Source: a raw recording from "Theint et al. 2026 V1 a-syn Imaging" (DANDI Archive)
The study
Thy1-jRGECO1a mice were injected in primary visual cortex (V1) with alpha-synuclein pre-formed fibrils, which seed aggregates, or a control solution, then imaged awake through a cranial window over the following months. The authors ask how cortical alpha-synuclein pathology affects spontaneous and visually evoked neuronal activity.

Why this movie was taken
It is one of many recordings and was not chosen for what it shows. The mouse is awake and head-fixed, 4 months after injection; which injection it got is not stated. Two-photon imaging of upper-layer V1. jRGECO1a brightens when neurons and their processes fire; it does not report aggregates. Left: fluorescence. Right: the same field as dF/F above each pixel's 30th percentile, black 0% to white +73%; faint flickering grain is photon noise. By protocol, gratings in one of 8 directions drift for 1 s, then 3 s of gray; onsets and directions are not in the file. The clip is 59.6 s (raw frames 353-952 of 1500, 10 Hz, 4 averaged, so 0.4 s per frame), blurring fast events. Pixels 1.1 µm. Frames are rigidly aligned; depth motion and bleaching are uncorrected. Orientation may be rotated or mirrored.

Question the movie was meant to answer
Which cells or processes, if any, change in brightness during grating presentation, when and where?

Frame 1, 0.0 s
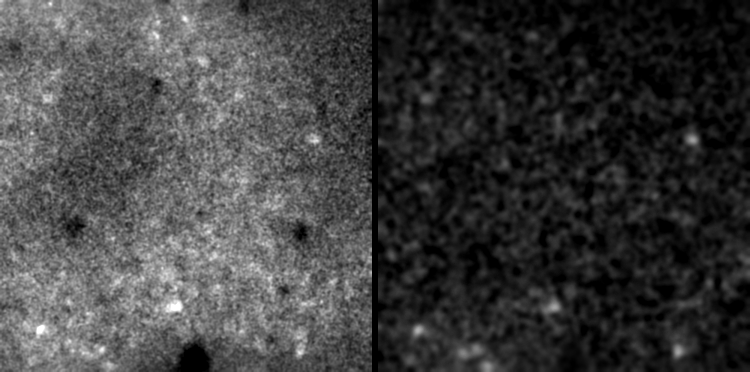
This is upper-layer visual cortex in an awake mouse. Thy1-driven jRGECO1a is carried mainly by excitatory pyramidal neurons, so the diffuse glow is mostly neuropil, a dense mesh of dendrites and axons too fine to resolve singly, with a few compact bright profiles that are probably small somata or thick dendrites cut across. Dark round holes are probably vessels, including a large one at the tissue edge, and the broad dim zones are probably shadows of vessels lying above. When a neuron spikes, calcium enters through voltage-gated channels, binds the sensor and brightens it within tens of milliseconds; the signal then takes several hundred milliseconds or more to fade. In mouse V1, many neurons prefer particular grating directions, so successive stimuli should recruit different subsets, while running and arousal can raise activity broadly. Alpha-synuclein aggregates might disturb this balance, but they are invisible here and this mouse's injection is unknown.

At this moment the network is mostly quiet. The neuropil sits near baseline, while a handful of scattered profiles, several near the large vessel and one isolated on the far side, stand modestly above their own baselines, suggesting sparse recent firing. One frame cannot say whether a grating or spontaneous activity drove them.

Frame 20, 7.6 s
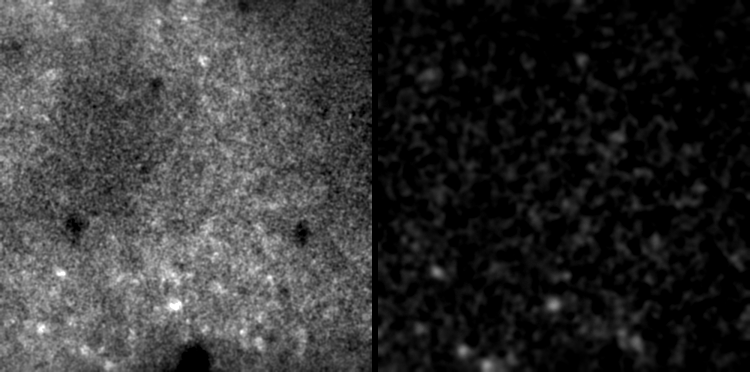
Small groups of neurons or dendrites fire in turn, while the surrounding neuropil rises and falls more gently. By 1.2 s the earlier profiles have faded. At 2.4 s the neuropil is about 14% brighter across the field and a profile beside the large vessel flares. Both are gone by 2.8 s, when the whole field dims evenly to below its usual level; calcium clearance alone would leave some of the rise behind, so a drop in arousal or a brief optical or motion effect may add to it.

That profile fires again at 4.0 s, together with a different set farther into the tissue. The neuropil has been climbing since 3.6 s and peaks at 4.8 s, about 12% up, as other profiles near the large vessel fire; most of this has faded by 5.6 s. A weaker lift follows at 6.4 s. From 7.2 to 7.6 s a few profiles near the vessel that were active at 0.0 s are bright again, so these processes are probably refiring.

Changing membership fits direction-tuned responses, but three lifts at 2.4, 4.8 and 6.4 s share no single spacing, so spontaneous firing or arousal could account for some of them.

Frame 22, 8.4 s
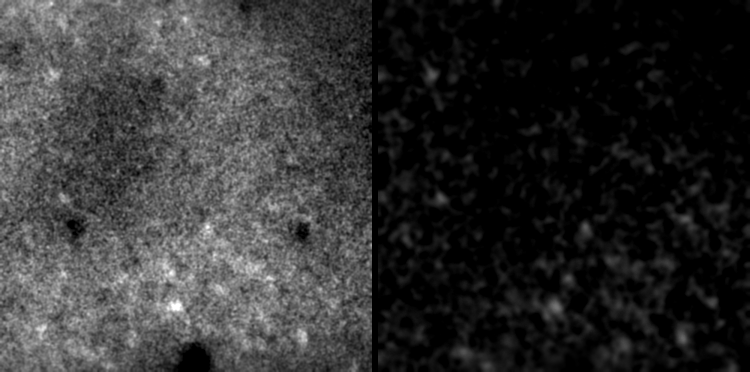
One profile a short way in from the large vessel keeps firing while the rest of its group falls silent. Already strong at 7.2 s and weaker at 7.6 s, its jRGECO1a signal rises again at 8.0 s, as the other profiles active at 7.6 s fade, and is clearly weaker by 8.4 s. This is probably one more burst in one soma or thick dendrite, followed by calcium clearance, rather than renewed firing of the whole group.

By 8.4 s the neuropil in the vessel-side half is slightly and patchily raised, with a few faint new profiles, while the far side sits at or below baseline. That is probably weak, uneven local input. The shared fine texture of the tissue matches from frame to frame as well here as elsewhere, so nothing marks a shift of the imaging plane, although a small one could pass unnoticed. So weak and local a rise is not, by itself, a grating response.

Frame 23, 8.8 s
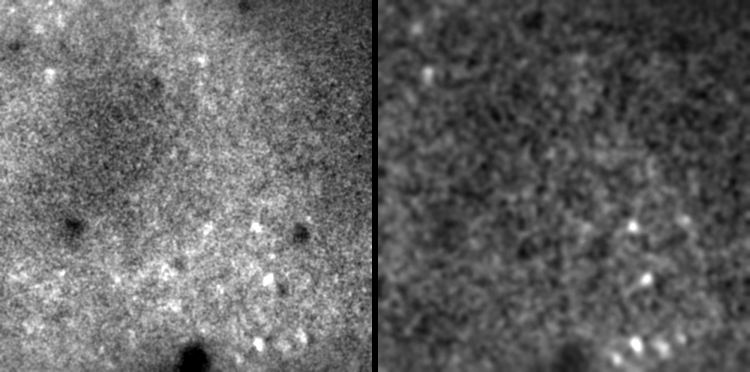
A new set of neurons or thick dendrites fires strongly, while the neuropil rises by about a fifth across nearly the whole field. Within 0.4 s, two compact profiles between the small and large vessels jump to near the top of the dF/F range, with a cluster beside the large vessel and a weaker pair far across the tissue. The profile that was bursting at 8.0 s no longer stands out. Such a fast onset fits bursts of spikes loading jRGECO1a with calcium. The broader lift probably sums many axons and dendrites; in other mice, V1 neuropil responds to moving gratings more reliably than nearby somata do [PMC5519560].

The vessel holes look slightly fuller, most clearly the small one with an active profile at its rim, but the shared fine texture shows no larger change of plane than in quieter moments. Activity is the simpler explanation for the rise.

This lift comes 4.0 s after the one at 4.8 s, as one stimulus cycle would predict. Two lifts cannot yet separate visual drive from a burst of arousal.

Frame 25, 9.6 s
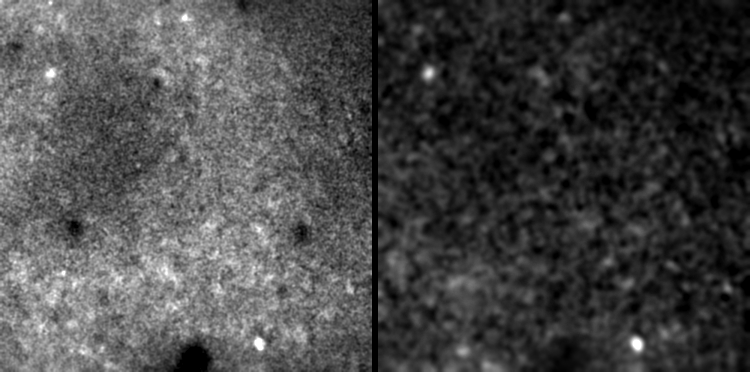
Most of the field falls quiet, but two profiles stay active or recruit further. The profile beside the large vessel holds at the top of the dF/F range from 8.8 to 9.6 s, and the isolated one on the far side brightens by 9.2 s and is still strong at 9.6 s. Holding this level for 0.8 s suggests continued or repeated spiking keeping jRGECO1a loaded with calcium, at two widely separated sites.

The pair between the vessels ends differently: one member has lost about half its signal by 9.2 s, and the other loses most of its excess by 9.6 s. The neuropil stays raised at 9.2 s, then loses about half of its rise in one 0.4 s step. In mouse V1 the jRGECO1a signal halves in about 0.39 s once a grating ends [PMC4846379], so this is the fall expected when shared spiking stops and calcium is cleared. No shift of the imaging plane is needed to explain it.

A rise lasting roughly 0.8 s followed by clearance is what a 1 s grating could produce, but one such event does not prove that cause.

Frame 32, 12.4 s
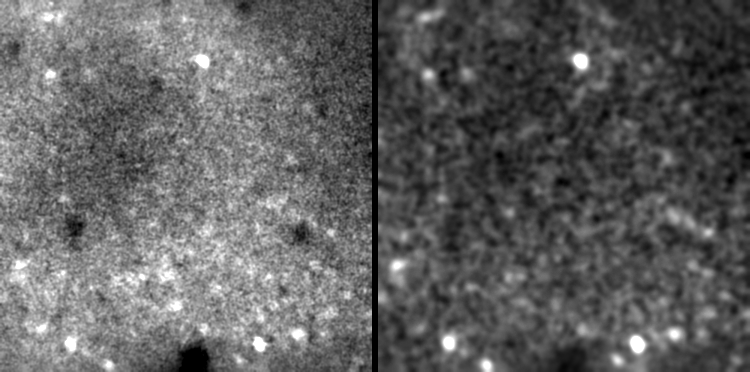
The tissue dips to baseline and then climbs into renewed, widespread activity. At 10.0 s the neuropil on the far side is back at baseline. The profile beside the large vessel has lost about half its signal, as jRGECO1a clearance predicts, and the isolated far-side one has faded somewhat faster. At the same moment two other profiles to that side of the large vessel switch on against the quiet background, and a third near them fires at 10.8 s, so local bursts continue in the trough.

The neuropil then recovers into a lift at 11.2 s, with many scattered profiles active. One beside the small far-side vessel is faint at 10.4 s, inconspicuous at 11.2 s, then strong from 11.6 to 12.4 s. The large-vessel profile is bright again from 11.2 s and is joined by a strong one across the vessel and another at the lateral edge. Profiles persisting while neighbours turn over suggest repeated spiking in those cells or thick dendrites.

At 12.4 s the neuropil jumps by about a fifth, alongside a short streak that is probably a dendrite. Lifts at 4.8, 8.8 and 12.4 s are close to 4 s apart, which begins to favour the stimulus cycle, though the 11.2 s lift lies outside it.

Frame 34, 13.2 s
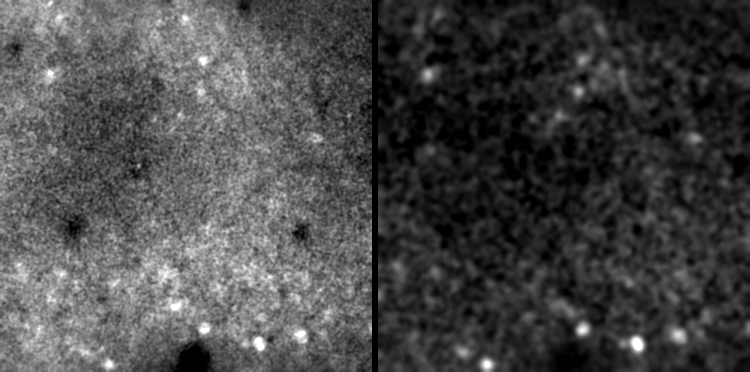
The shared activity wanes over this interval while a few cells or thick dendrites near the large vessel stay active. The neuropil falls in two steps, at 12.8 and again at 13.2 s, and the dendrite-like streak disappears. The strong far-side profile dims in stages and is weak by 13.2 s, as expected if spiking stopped and calcium was then cleared from jRGECO1a. A smaller profile next to it appears at 12.8 s and weakens too; it could be a neighbour firing briefly or another process of the same cell.

Near the large vessel, several profiles hold their signal throughout, which suggests continued spiking. One just beside it newly brightens at 12.8 s and persists, while the strong profile across the vessel loses a good part of its signal at 12.8 s and is gone at 13.2 s. These opposite courses within 0.4 s favour separate firing in neighbouring cells, since clearance can account for the loss and a field-wide change would have moved them together.

The neuropil peak and the late-firing profile follow the previous lift by about one cycle, but the cause is not yet settled.

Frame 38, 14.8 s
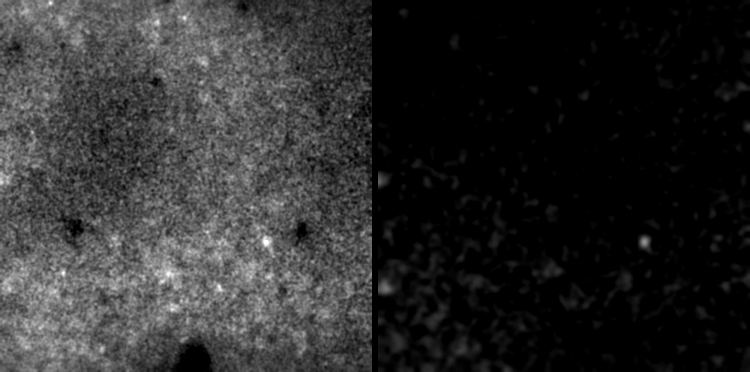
The network sinks into a trough, while one soma or thick dendrite beside the small vessel on the large-vessel side fires alone. Its jRGECO1a signal appears at 14.0 s, peaks at 14.4 s and is weaker by 14.8 s, as expected from a brief burst followed by calcium clearance. It brightens while its surroundings dim, so a field-wide change cannot explain it.

The profiles beside the large vessel that I took to be spiking mostly fall silent. One fades in steps through 13.6 and 14.0 s, consistent with clearance, while others weaken by 13.6 s. A small cluster to one side of the vessel, within a patch of raised neuropil, lasts until 14.4 s.

The neuropil declines by 3-4% per step and lies below baseline across most of the field by 14.8 s. So gradual a fall fits waning shared input or arousal, with calcium being cleared. The lone burst comes about 2 s after the lift, so it could be spontaneous or a delayed response.

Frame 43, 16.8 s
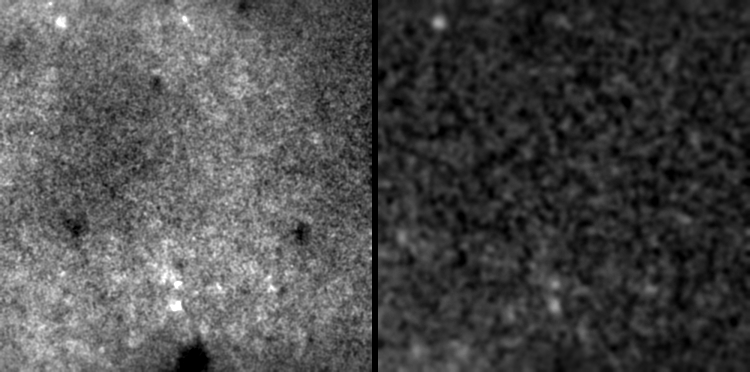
The network climbs out of its trough, first with one process firing nearly alone, then with a shared rise. The profile beside the small vessel is dim by 15.2 s and gone by 15.6 s, completing the burst-and-clearance course described at 14.8 s. Meanwhile a soma or thick dendrite at the lateral edge of the field, already faintly active, brightens to a plateau at 15.2-15.6 s while the neuropil stays low. It then falls by more than half by 16.0 s and by more than half again by 16.4 s, close to the decay expected of jRGECO1a once spiking stops.

The neuropil recovers gradually through 16.4 s, then lifts by about 11% across the field at 16.8 s, as a far-side profile and a pair near the large vessel brighten modestly. Few profiles fire strongly, so this lift is mostly shared neuropil activity.

Lifts near 4.8, 8.8, 12.4 and 16.8 s are roughly 4 s apart, so grating drive is increasingly likely, although arousal could still contribute and the onset times are unknown.

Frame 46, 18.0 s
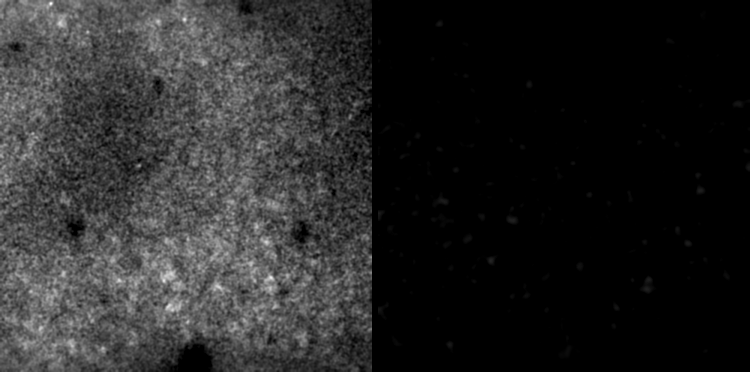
The network's brief shared lift collapses, and almost no process stands above baseline by the end. The far-side profile is nearly lost by 17.2 s, while the pair near the large vessel weakens at 17.2 s and merges into its surroundings by 17.6 s, a staged fade consistent with spiking stopping and calcium clearing. One small profile to the side of that pair is faintly raised from 17.2 to 18.0 s, perhaps weak residual firing.

The neuropil loses a little over a third of its rise by 17.2 s and most of it by 17.6 s, about the pace of jRGECO1a clearance after a short response, so the brevity of the lift does not argue against grating drive.

The next step differs: by 18.0 s the whole field dims evenly by about a tenth, to some 9% below its usual level. Clearance of the lift cannot by itself undershoot baseline. Falling background activity or lower arousal probably contributes, and a brief optical or motion effect remains possible.

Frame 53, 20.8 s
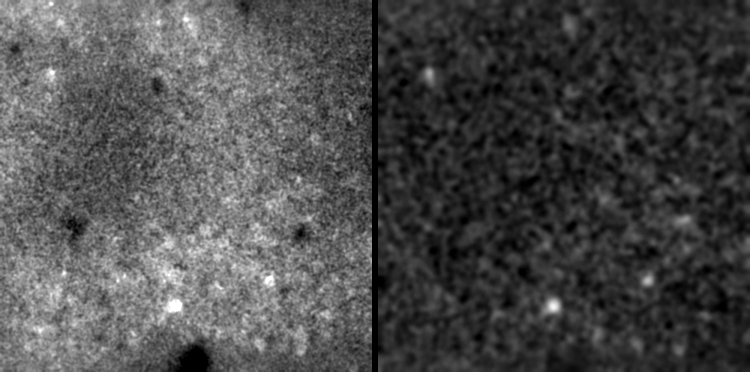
The network recovers from its trough: different somata or thick dendrites fire in turn, while one near the large vessel builds up. Neuropil returns patchily at 18.4 s and more widely by 18.8 s, dips near the large vessel at 19.2 s, then climbs, first on the far side at 19.6 s and over the whole field by 20.8 s. A far-side profile, faint at 18.8 s, flares at 19.2 s, has fallen by about half at 19.6 s and is gone by 20.0 s, the course of a brief burst followed by calcium clearance. The one bright at 20.8 s lies apart from it, and is the isolated profile that fired during the lifts near 9.2 and 12.4 s.

Two profiles between the vessels stand out at 20.0 s, but neither does by 20.8 s. Meanwhile, the profile just inside the large vessel becomes clearly the strongest, rising steeply from 20.0 s to 20.8 s, which suggests repeated spiking that loads jRGECO1a faster than calcium clears.

The raised neuropil at 20.8 s again falls 4.0 s after the last peak. This recurrence favours grating drive for the lift and makes the isolated far-side profile a candidate responder, whereas the burst at 19.2 s fell between lifts.

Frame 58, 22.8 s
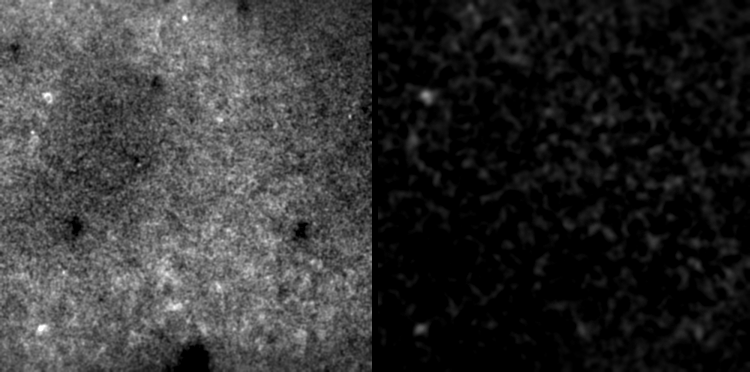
The network falls back from its lift, while a few somata or thick dendrites fire as the neuropil sinks. The profile just inside the large vessel stays strong at 21.2 s, loses more than half its signal by 21.6 s, briefly reappears at 22.4 s and fades again. The first fall is close to what jRGECO1a clearance predicts after spiking stops, and the reappearance suggests a second, weaker burst.

A profile to its side appears at 21.2 s and largely fades by 21.6 s, whereas one at the lateral edge appears at 21.6 s and remains modestly active. On the far side, the isolated profile that lit up at 20.8 s stays bright at 21.2 s, then the signal passes to a close neighbour about 25 µm away, visible from 22.0 s and strongest at 22.8 s. These brighten against dim surroundings, favouring local firing.

The neuropil falls in two steps to 21.6 s and stays low. Another post-lift trough fits a rough 4 s cycle, without proving grating drive.

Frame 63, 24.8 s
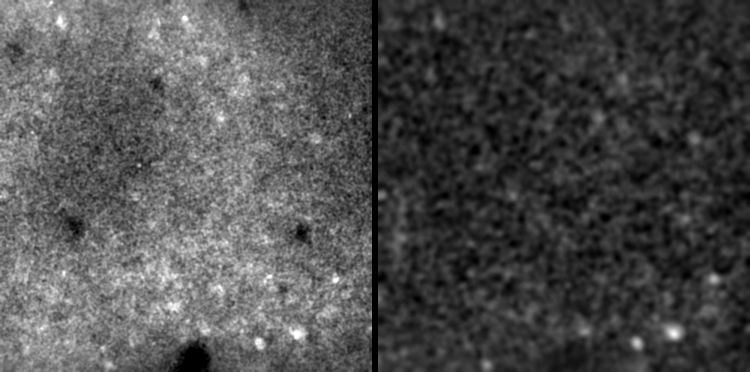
The network passes through a trough and then climbs into another shared lift, with different somata or thick dendrites firing at each stage. The neuropil is at its lowest for this interval at 23.2 s, when the far-side profile drops from moderate to barely above its surroundings within 0.4 s; that is a fast loss, but the signal was small, so clearance plus photon noise could account for it.

At 23.6 s a profile at the far edge and one just inside the large vessel, the same one that flared at 20.8 s, brighten against dim surroundings. The latter is gone by 24.0 s, whereas the far-edge one peaks then, weakens at 24.4 s and is lost by 24.8 s, a course fitting a burst followed by calcium clearance. As it fades, the neuropil rises in steps, and by 24.8 s a pair beside the large vessel has switched on abruptly. Both members also fired in the lift near 12.4 s, so the lift is recruiting cells or processes seen before.

This lift again comes 4.0 s after the last, strengthening the case for grating drive, though without onset times arousal cannot be excluded.

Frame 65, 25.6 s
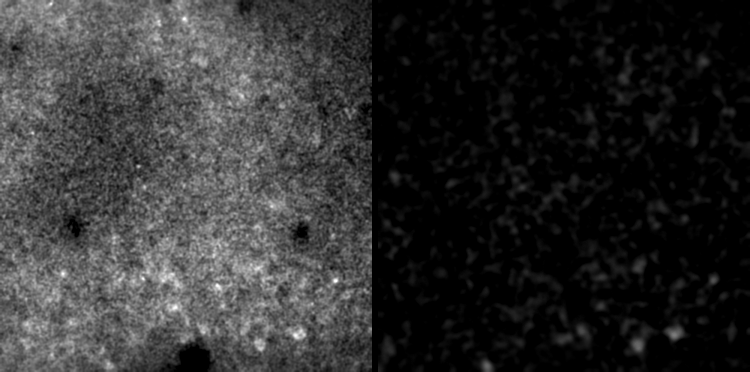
The network's shared lift collapses, while a few somata or thick dendrites near the large vessel outlast it. The neuropil loses about half of its rise at 25.2 s and slightly undershoots baseline by 25.6 s. Over the first step, the pair beside the vessel and the small profile to its side hold much of their jRGECO1a signal, and the profile just beside the vessel brightens from faint to clear. That profile was also late at the previous strong lift, when it appeared at 12.8 s as the neuropil was already falling. Signals that persist or grow as the surroundings dim favour local firing, with calcium lingering on the sensor.

By 25.6 s all four have dimmed together but remain visible, consistent with spiking stopping and calcium clearing. The pace of the neuropil fall also suits clearance, and the shared fine texture gives no sign of a larger change of plane than usual.

The quick reversal resembles that after 16.8 s and is compatible with a brief visual response, although falling arousal could also end a lift.

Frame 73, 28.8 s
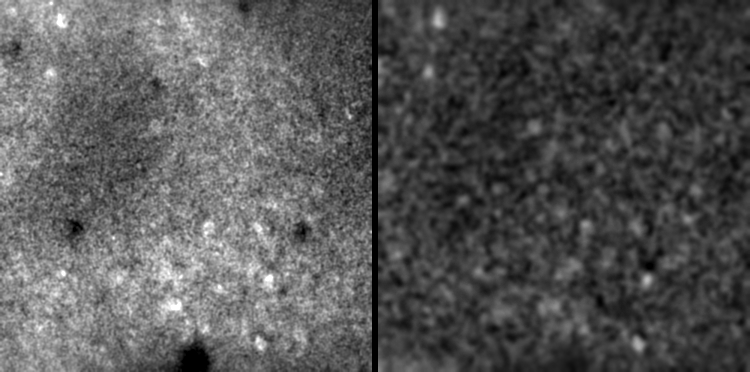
The network reaches another deep trough, then climbs into a further shared lift that recruits different somata or thick dendrites. By 26.0 s the large-vessel profiles are lost and neuropil lies below baseline almost everywhere, nearly as low as at 18.0 s. Calcium clearance was under way, but so uniform an undershoot suggests that background activity or arousal also fell.

Before the lift, one profile in mid-field builds from a diffuse patch at 26.8 s to a peak at 27.2 s and is faint by 27.6 s, fitting a brief burst and clearance. A far-side profile weakens over the same period. At 28.0 s a profile between the small and large vessels, which also fired at 8.8 and 20.0 s, is the brightest in the field and then fades, while one near the mid-field site brightens at 28.4 s and weakens by 28.8 s. By then the neuropil is up by about 16%, and two profiles at the far side, one beside the small vessel and one near the large vessel stand out.

Lifts near 4.8, 8.8, 12.4, 16.8, 20.8, 24.8 and 28.8 s now make grating drive the better explanation for the rhythm, with the changing cells compatible with direction tuning.

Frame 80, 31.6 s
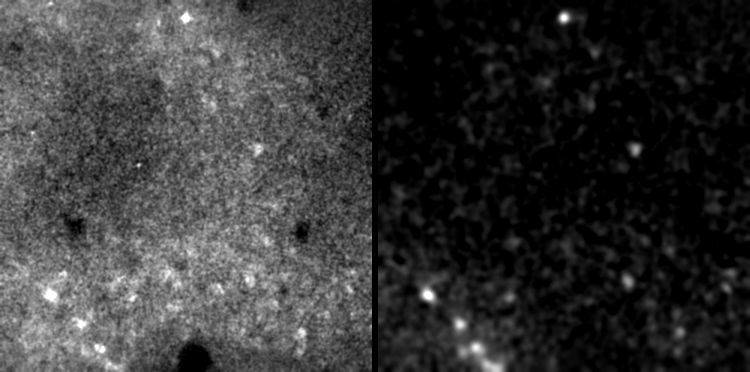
A local group of dendrites or small somata fires strongly outside the 4 s rhythm, at the tissue edge to one side of the large vessel. The field-wide lift falls by 29.2 s, leaving the profile just inside that vessel and the isolated far-side one active through 29.6 s. At 30.0 s a row of spots at the edge switches on near the top of the dF/F range, within a patch of raised neuropil that brightens about three times as much as the rest of the field. The row dims at 30.4 s, the patch flares again at 30.8 s, and part of the row remains at 31.6 s as the rest of the field sinks back to baseline. Its alignment suggests one dendrite crossing the plane, though several neighbouring cells are possible.

Another profile extends the row strongly from 31.2 s, and one at the far edge flares alongside it; both persist at 31.6 s. Two across the vessel are bright at 30.8 s and much weaker by 31.2 s, roughly the fall that calcium clearance allows; one of them had already fired at 30.0 s.

The wider neuropil also lifts at 30.0-30.8 s, between the expected peaks at 28.8 and 32.8 s, so spontaneous firing, arousal or a delayed response adds to any grating drive.

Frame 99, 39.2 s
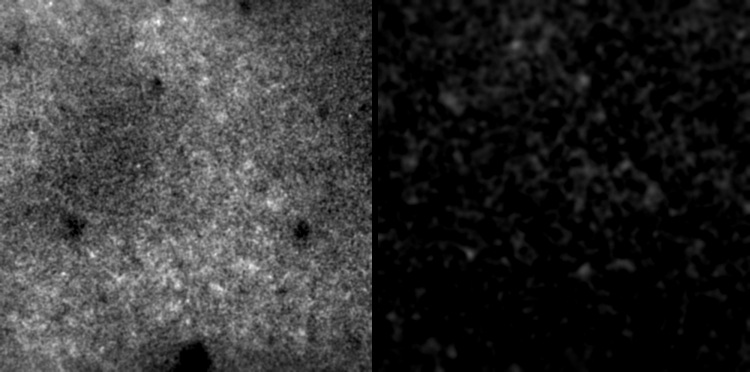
The edge group stops firing, and the network then passes through a deep trough, two further lifts and another quiet spell. At 32.0 s a profile across the large vessel from the row fires strongly against dim surroundings and then loses signal in steady steps to 32.8 s, a clear burst followed by calcium clearance. The row dims in place while neuropil brightens around it at 32.8 s; a field-wide change cannot explain these opposite trends, whereas clearance fits well. The profile that extended the row outlasts it, and the far-edge one fades in steps to 32.4 s.

By 34.0 s almost nothing exceeds baseline. Neuropil lifts at 35.2 s with only weak scattered profiles, dips at 36.0 s, then lifts again at 36.8 s, when one soma or thick dendrite to the side of the large vessel fires strongly, as it did at 4.8 s. It is fading at 37.2 s and lost by 38.0 s. By 39.2 s the vessel-side half lies mostly at or below baseline, with faint patchy signal farther in.

Lifts at 32.8 and 36.8 s match the 4 s recurrence, supporting grating drive. The one at 35.2 s lies outside it, so spontaneous activity or arousal also raises the whole field at times.

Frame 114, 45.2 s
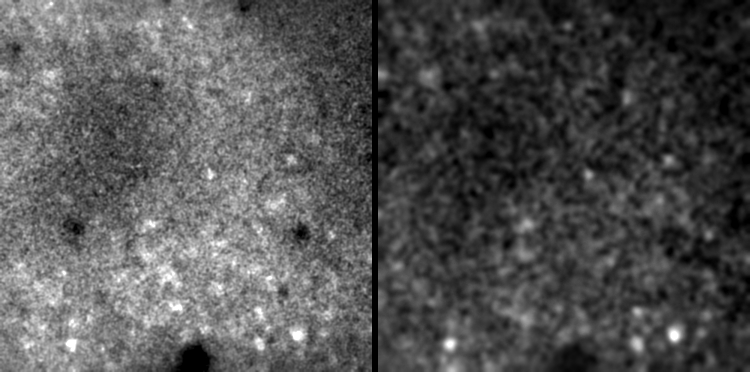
The network rebounds twice from near-silence, and the second lift recruits far more cells or processes. Neuropil lies below baseline almost everywhere at 40.0 s and peaks at 40.8 s, as profiles just beside the large vessel and in mid-field brighten; the isolated far-side one follows at 41.2 s as the neuropil falls. The field then empties to its dimmest point so far at 42.4 s. From 42.8 to 43.2 s two somata or thick dendrites, one in mid-field and a stronger one between the small and large vessels, brighten against dim surroundings, favouring local firing; both are lost by 44.0 s.

From 44.4 s neuropil climbs in three steps to about 15% above baseline at 45.2 s, most strongly in the vessel-side half, with intense profiles flanking the large vessel. Shared input with bursts in selected cells fits well.

Peaks at 40.8 and 45.2 s extend the 4 s rhythm. The later set includes the profiles beside and across the large vessel and the isolated far-side one that fired in the strong lift at 12.4-13.2 s, about 32 s earlier. Eight directions at 4 s each take 32 s, so this return would be expected if tuned cells saw the same direction again.

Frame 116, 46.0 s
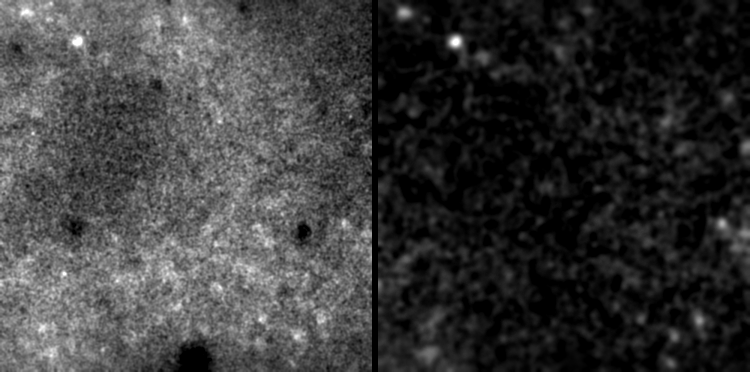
The shared lift collapses and activity passes to different somata or thick dendrites. Neuropil falls sharply by 45.6 s and is near baseline across most of the field by 46.0 s. On one side of the large vessel, the strongest profile dims in stages through both steps, and its neighbour weakens too, fitting an end to spiking followed by calcium clearance. The bright profile on the opposite side is nearly lost by 45.6 s, faster than jRGECO1a usually decays, so some brief movement may add to that one loss. The profile just beside the vessel, already moderately active at 44.8 s, holds its signal at 45.6 s while its surroundings dim, again outlasting the lift as it did near 13.2 and 25.2 s.

At 46.0 s a far-side profile flares strongly against dim surroundings, with a weaker one nearby and others at the lateral edge. Local bursts are the likeliest cause. The same far-side profile flared at 19.2 s and less strongly at 38.4 s, each time between lifts and at no regular interval.

The brief lift fits grating drive, whereas that far-side firing looks spontaneous.

